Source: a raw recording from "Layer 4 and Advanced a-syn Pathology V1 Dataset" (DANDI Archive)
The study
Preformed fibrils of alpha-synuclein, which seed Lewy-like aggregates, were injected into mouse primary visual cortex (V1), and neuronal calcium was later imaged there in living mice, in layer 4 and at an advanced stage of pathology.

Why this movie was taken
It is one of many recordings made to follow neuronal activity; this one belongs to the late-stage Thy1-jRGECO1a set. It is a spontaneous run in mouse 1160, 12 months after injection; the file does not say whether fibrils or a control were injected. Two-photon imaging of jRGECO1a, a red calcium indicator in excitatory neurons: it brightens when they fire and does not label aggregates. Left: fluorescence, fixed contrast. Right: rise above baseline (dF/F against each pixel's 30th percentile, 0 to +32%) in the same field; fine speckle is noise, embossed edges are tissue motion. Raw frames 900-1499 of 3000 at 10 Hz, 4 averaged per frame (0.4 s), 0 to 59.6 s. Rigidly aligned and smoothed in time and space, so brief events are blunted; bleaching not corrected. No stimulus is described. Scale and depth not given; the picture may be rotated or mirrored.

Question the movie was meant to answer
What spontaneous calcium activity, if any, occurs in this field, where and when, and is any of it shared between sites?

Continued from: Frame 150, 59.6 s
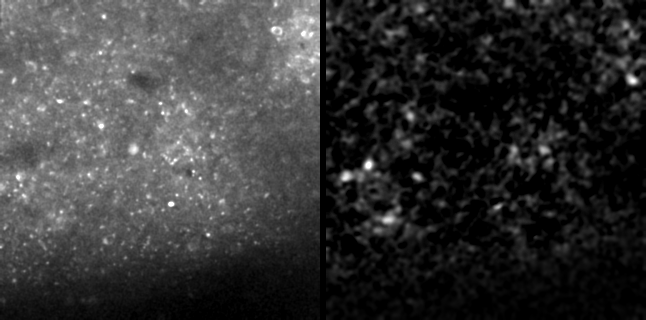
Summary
Excitatory neurons in this resting cortex fire sparsely and in changing combinations, on top of a neuropil signal that swings across the whole field. Spikes admit calcium, jRGECO1a brightens, and extrusion dims it. Many sites fade within about a second; Thy1-jRGECO1a half-decays in 0.11-0.18 s in other mice (PMC6181368), so longer rises probably mean repeated spiking. Several sites were already raised at 0.0 s and cleared over the next 1.6 s. Somata up and right of the upper vessel and elsewhere rose with neuropil at 13.6 s, then declined at different times. A punctum left of that vessel brightened at least ten times, including at 10.4-12.0, 16.8-19.2, 22.4-24.0, 31.6-34.0, 42.4 and 46.4 s. A left-sided bout at 22.8 s was followed by a broader one at 24.4 s. Neuropil dipped about 8% at 4.8 s, 6% at 25.6 s and 16% at 54.8-55.6 s, then returned. A left-side group strengthened to 59.6 s. Tissue movement is clear only at about 48.8-50.0 s, and neuropil brightness is almost the same late as early outside the dips, so bleaching matters little.

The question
The movie answers largely. Spontaneous activity is clear: compact sites, several matching somata, brighten and fade throughout the minute at different times. The firmest examples also change in raw fluorescence, such as the punctum at 16.8, 31.6 and 42.4 s. The ring soma at 49.6-50.0 s is weaker evidence, because it coincides with the movement. Some activity is shared. Separated sites are raised together at 13.6 s and 30.4-30.8 s, neighbouring sites overlap at 45.2-46.8 s, and neuropil rises and falls across the field almost simultaneously. In the dips at 4.8, 25.6, 40.0 and 54.8-56.0 s, diffuse neuropil falls while static puncta keep their sharpness and brightness, which favours shared calcium decline, resembling brief network lulls, over movement or loss of light. Another spontaneous recording from this mouse shows similar dips. Staggered somatic decays show individual timing, and 0.4 s frames hide spike order. Unknown injection status and unlabelled aggregates prevent any conclusion about pathology; in fibril-seeded somatosensory cortex spontaneous activity rose, but resting pairwise correlation did not differ (PMC8643497).

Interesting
1. The recurrent punctum fires in both low and raised neuropil, without a fixed place in shared episodes, and follows the field-wide signal less closely (correlation 0.26) than several somata do (0.43-0.65). An oblique process lit up with it at 22.8 s. It could be a small, unusually excitable soma or a thick dendrite with strong local input. I am sure of the recurrence, unsure of its identity and cause. A z-stack, faster imaging and targeted patch recording would test this.

2. The brightest lower body barely changes and appears as a hole in raised neuropil at 30.4 and 48.8 s; the brightest central body shows no clear transient and dims slowly. They may contain lipofuscin or lysosomally stored indicator, or be unhealthy or silent neurons. Their weak response is moderately certain, the cause is not. Spectral imaging, uninjected controls and histology for lysosomes and phosphorylated alpha-synuclein would help.

3. The ring-shaped soma just below the vessel and its right-hand neighbour tend to be active together, but without a fixed order: the ring led at 29.6 s, the neighbour at 39.6-40.8 s, and both rose together at 45.2 s. This suggests common input with variable spike timing rather than one cell driving the other; their closeness could also mix their signals, so confidence is low. Test their pairing against shuffled data over all 3000 frames, then by single-cell photostimulation.

